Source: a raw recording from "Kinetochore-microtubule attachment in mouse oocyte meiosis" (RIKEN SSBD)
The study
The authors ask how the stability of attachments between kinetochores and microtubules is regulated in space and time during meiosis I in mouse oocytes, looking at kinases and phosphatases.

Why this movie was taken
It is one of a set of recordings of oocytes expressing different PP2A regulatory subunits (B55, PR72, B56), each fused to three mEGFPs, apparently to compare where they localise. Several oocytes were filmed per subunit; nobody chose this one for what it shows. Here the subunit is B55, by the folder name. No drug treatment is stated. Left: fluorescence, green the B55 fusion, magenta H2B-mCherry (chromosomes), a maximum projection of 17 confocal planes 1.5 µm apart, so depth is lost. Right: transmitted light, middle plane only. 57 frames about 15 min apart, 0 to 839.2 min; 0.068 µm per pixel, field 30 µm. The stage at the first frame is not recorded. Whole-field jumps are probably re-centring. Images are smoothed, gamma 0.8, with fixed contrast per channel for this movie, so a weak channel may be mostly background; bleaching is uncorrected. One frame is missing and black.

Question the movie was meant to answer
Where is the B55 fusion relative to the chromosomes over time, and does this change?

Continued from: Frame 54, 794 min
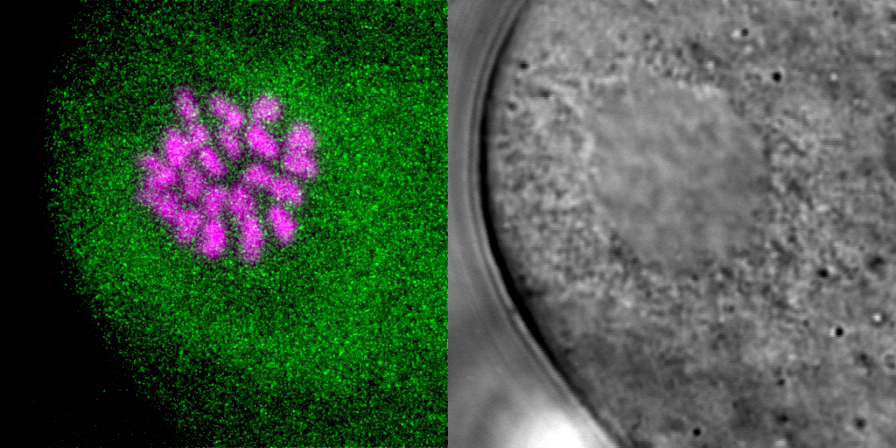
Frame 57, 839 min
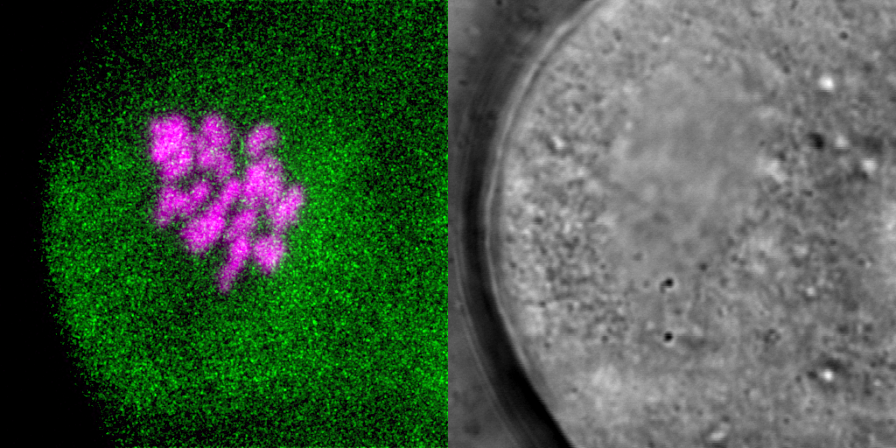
The oocyte probably remains arrested at, or close to, metaphase II, with its second spindle turning away from the end-on view. The roughly 20 dyads formed a round patch 12 µm across at 794 min. They overlap more from 824 min and by 839 min make an oblique band about 12 by 9–10 µm. Several dyads lie across this band, as expected for a plate beginning to show its side. The organelle-poor spindle area also loses its crisp, round outline, though a change of focus could contribute. Real reshuffling of dyads cannot be excluded, but no sisters separate, so nothing indicates anaphase II.

B55 still surrounds the spindle without kinetochore-like foci; specks over the dyads are no denser than in nearby cytoplasm. Over the whole movie, the fusion is kept out of the intact nucleus, enters at envelope breakdown, then stays diffuse and often depleted around the spindle. This shows no detectable chromosome recruitment in either division, although a weak or brief pool could escape this noisy projection.

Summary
This mouse oocyte went from prophase I through meiosis I to a probable metaphase II. Its nuclear envelope broke down between 45 and 75 min, letting B55 into the former nuclear space. The chromosomes condensed and spread by 120 min; from about 270 min, rod-shaped bivalents suggested bipolar pulling. In other work, Aurora B/C kinases destabilise attachments and PP2A-B56 opposes them (PMC7072534), so stable attachment builds up over hours. The slow congression here fits that: bivalents formed a loose band by 390 min, but some still projected poleward at 510–539 min. The spindle meanwhile appeared to migrate to the cortex, probably driven by actin. Homologues separated between 554 and 569 min, about eight hours after envelope breakdown, with one set entering the polar body. The retained chromosomes clustered at 584–614 min, then spread again by 659 min without visibly rebuilding a nucleus. A probable end-on plate appeared at 794 min, and no sisters separated by 839 min.

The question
The B55 fusion was depleted from the intact nucleus (0 and 45 min), entered at envelope breakdown (75 min) and then stayed diffuse. So its location changed, but apparently through loss of the nuclear barrier and partial exclusion by the spindle, not recruitment to chromosomes. It was lower across the spindle region than in outer cytoplasm at 315 and 390 min, and showed no kinetochore-like foci there, at anaphase (569 min) or in meiosis II (719 and 839 min). A B56 oocyte imaged the same way shows bright paired foci on its chromosomes within a few hours, so the method can reveal kinetochore recruitment; a second B56 oocyte showed at most weak foci, so one oocyte's silence is not proof. Immunostaining likewise found B55α spread through the cytoplasm after envelope breakdown, but mainly nuclear before it (PMC5432312), unlike this fusion. Noise, projection, 15-min sampling and the lack of a kinetochore marker could still hide a weak or brief pool, and the movie does not show where B55 is active.

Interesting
First, the spindle region became poor in B55 from about 165 min. B56 and PR72 fusions are depleted there too, and two other B55 oocytes show it more weakly, so it is probably a general property of the spindle region rather than something B55 does. The spindle could restrict large complexes physically, or the fixed contrast could exaggerate a modest difference in a dim oocyte. Free 3mEGFP and nocodazole washout, measured in single planes, would separate these.

Second, anaphase I began soon after bivalents still projected poleward. In other work, misaligned bivalents need not block the first division (PMC3898714), so the checkpoint may tolerate imperfect alignment once kinetochores are attached. I am moderately sure, because projection and tilt can mislead. Faster imaging with kinetochore and Mad2 markers, plus an Mps1 inhibitor, would test it.

Third, B55 stayed nearly undetectable in the polar body at 719 min, even though some H2B-mCherry there was bright. This probably does not mean that polar bodies lack B55: another B55 oocyte, expressing more, has clear fusion throughout what appears to be its polar body. Low expression, optical loss and the contrast floor are the likelier reasons here. Free 3mEGFP with a cytoplasmic reference in another colour would settle it.

